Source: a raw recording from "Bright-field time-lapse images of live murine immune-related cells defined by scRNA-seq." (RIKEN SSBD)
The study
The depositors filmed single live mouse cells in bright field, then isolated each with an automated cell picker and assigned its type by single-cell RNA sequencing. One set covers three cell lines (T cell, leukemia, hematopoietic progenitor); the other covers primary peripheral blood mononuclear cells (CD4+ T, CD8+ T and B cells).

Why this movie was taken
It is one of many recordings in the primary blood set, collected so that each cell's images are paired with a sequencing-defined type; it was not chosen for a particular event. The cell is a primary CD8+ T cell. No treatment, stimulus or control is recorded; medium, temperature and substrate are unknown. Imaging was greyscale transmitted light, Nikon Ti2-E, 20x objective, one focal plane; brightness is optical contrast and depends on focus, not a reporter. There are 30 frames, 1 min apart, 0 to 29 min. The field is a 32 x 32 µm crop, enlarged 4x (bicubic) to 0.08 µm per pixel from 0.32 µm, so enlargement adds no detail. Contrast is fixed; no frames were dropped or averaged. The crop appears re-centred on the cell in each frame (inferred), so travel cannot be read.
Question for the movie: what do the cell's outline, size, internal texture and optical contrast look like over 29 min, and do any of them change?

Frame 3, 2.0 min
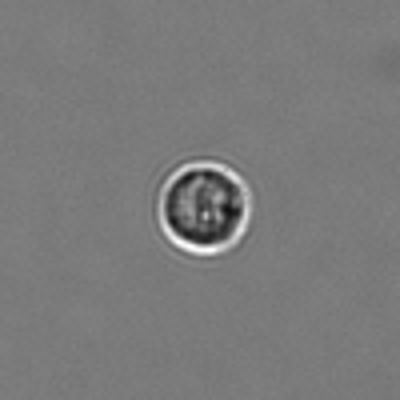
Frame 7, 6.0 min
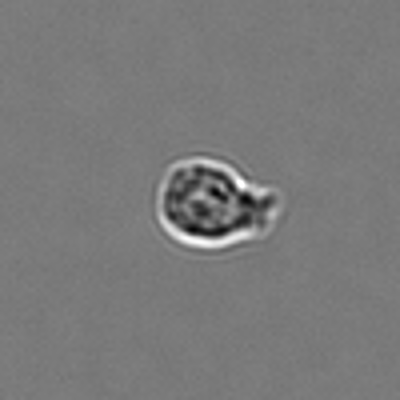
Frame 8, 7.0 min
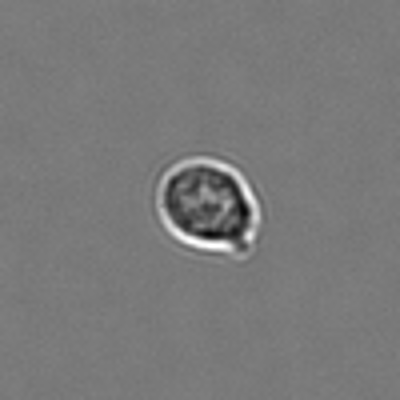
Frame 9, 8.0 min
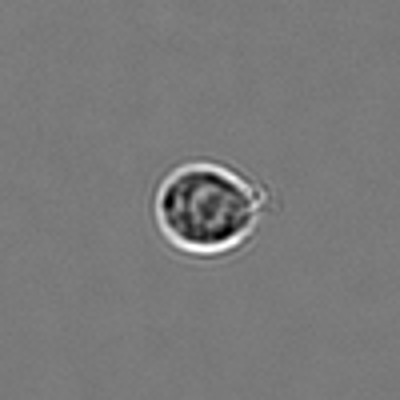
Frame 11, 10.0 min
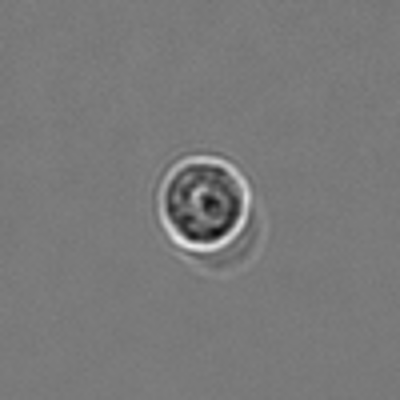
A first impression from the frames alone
Background smudges and the exposure offset agree on one direction of travel, despite re-centring. Seen: a faint out-of-focus smudge lies near the field edge at 2 and 3 min, and another at 21 and 22 min. If each pair is one object, it shifts by very roughly 5 to 7 µm per minute, up and to the left relative to the centred cell. In every blended frame from 10 to 21 min the newer exposure lies below, to the right or both relative to the older one, and the weak extra exposure at 28 min lies to the same side. Inference: the round cell moves persistently down and to the right. If the newer tile was taken second, a 1.5 to 3 µm offset at that speed implies some tens of seconds or less between tiles. Travel was thought unreadable here. Crawling T cells can reach such speeds, but with no lasting front or rear, drift, rolling or stage drift seems likelier.

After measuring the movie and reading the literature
Camera dirt reveals a blood cell drifting steadily
Although each frame is re-centred on the cell, faint marks fixed to the camera's image tiles show that this T cell moved about 0.25 mm in one direction in 29 minutes, and 3 of 5 other cells moved the same way, so it was probably carried along rather than crawling, though no inert bead was there to prove it.

What cannot be tested comes first: there is no inert debris, uncropped frame or still cell from this plate, so whether the cell was carried, crawled, or sat on a moving plate is inferred. That it travelled relative to the imaging frame is measured.

The smudges at 2-3 and 21-22 min are real, and others exist. The whole faint background mottle moves with them. With the cell masked, 29 of 29 one-minute steps give one clear shift, against 0 of 50 in mismatched pairs, and two-minute shifts agree with the sum of steps in 28 of 28. The cell moves down and right in all 29 steps at about 9 um/min, some 256 um, straightness 0.99.

A second measurement agrees. Noise dips to about 0.73 of its level, first at the lower edge, as when two exposures are averaged, and the lower-right copy gains weight in step with distance (r 0.99). The cell is crossing a stitched overlap about 114 um wide. In 12 of 12 doubled frames the incoming copy lies down-right by 1.4-3.2 um, about 15 s at this speed.

Processing made the doubling: blending of tiles, then cropping. Re-centring makes the background appear to move, but cannot itself create a consistent direction unless the cell moves across the tiles; two still cells show none. Misregistration may add to the offset. In plate5_67 the offset shrinks when the cell slows, but in the main movie the step-by-step link is not robust.

Of 5 other movies, 3 move and 2 do not. The four moving cells, CD8+, B and CD4+ from four plates, share net direction within 8 degrees (chance about 6.5e-5). This is the main case for passive transport, which I put at 85%. Against it, plate7_40 is polarised like a crawling cell at frames 3-11, the main cell has a brief projection, and speeds suit crawling. But elongated steps in plate7_40 are slower, not faster (8.4 against 10.3 um/min), though time confounds this. The CD4+ cell keeps moving with protrusions for several minutes and stops only after frame 25, so attachment as the cause of arrest is plausible, not shown. Stage drift, 8%, is opposed only by analogy with other plates. Flow, tilt, convection and stage shaking are not separated, and rising speed in three of four moving cells is unexplained.

The record mentions no mosaic or drift and no paper was found. The nearest opened paper treats fixed background in mosaics as a defect. What is new is the application: speed can be recovered from these crops, and doubled cells are overlap artefacts. As biology it is ordinary.

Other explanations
1. Stage or plate-1 drift, about 8%. Would give the same background and ghosts. Against, by analogy only: plate 5 has a still and a moving cell (same session not known), and the moving one stops; 256 um in 29 min is large for a stage. Not excluded for this movie.

2. Active crawling, about 5%. For: speed, polarised plate7_40 cell, brief projection here. Against: shared direction in 4 of 4 moving cells of three types, straightness 0.95-0.99, no gain in speed with elongation. Rolling against sliding cannot be told apart.

3. Tile misregistration makes the offset. Not the main cause, but a contribution is not excluded. In plate5_67 the offset falls from a mean (1.06,2.72) um in frames 4-12 to 0.56-1.42 um in frames 13-15, when the cell slows in the overlap (offset against mean adjacent step r 0.63, one-sided p 0.016, n 12). Weakening this: the fixed template was made from those same frames, and the main movie shows no robust step-by-step link (0.39 and 0.46 where error is shared, 0.07 and 0.00 otherwise). Offset/step is also not one constant: about 0.25 min here, about 0.4-0.6 min in plate5_67.

4. Smudges are floating objects: rejected, locked to the background within about 3 px.

5. Chance registration: rejected, 29/29 against 0/50 in negative controls.

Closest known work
Nearest: PMC7308847 (opened at matching passages): bright-field mosaics carry dust and fixed-pattern noise. Same: fixed background surviving in stitched images. Differs: removed there as a defect, not used to measure a cell's travel.
PMC5504007, MIST (opened at matching passages): linear or non-linear blending in tile overlaps; cites work on mosaics with moving objects. Differs: no cell speed from doubled images in the passages read.
PMC11355451 (opened at matching passages): drift estimated from background. Differs: corrects displacement of the sample; here the reference is the tile frame.
PMC11520405 (abstract only): immune cells can exceed 10 um/min, described as migration.
Left as new: only the application, recovering travel from these re-centred crops, and the shared direction in 4 of 6 movies of this dataset. No paper on passive drift of blood cells in wells was found, which is a search limit rather than evidence of novelty.

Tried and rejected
Matching background mosaics between movies to prove one shared sensor pattern: no match (best z 3.2-4.6); sensor coverage is small, so uninformative, but it leaves the camera origin an inference. Free-profile two-copy fits failed on plate5_67; the fixed template from frames 13-15 missed the weak ghosts of frames 1-3 and comes from slightly doubled frames. Offset-speed correlation in the main movie not trusted. Fits after frame 22 are shape change or noise. plate3_35 lies in an overlap early, copies not cleanly separable. Rotation matching (best-rotation r 0.48) does not prove rolling. 'Arrest as protrusions appear', in my first draft, was too strong: plate5_67 slows at frames 12-15 (2.1 um/min) before protrusions, moves 3.6 um/min at frames 16-22 with them, and stops only after frame 25. Step fluctuations are only weakly or inconsistently shared between movies (r -0.51 to 0.64). Searches on drift or convection of cells returned nothing relevant.

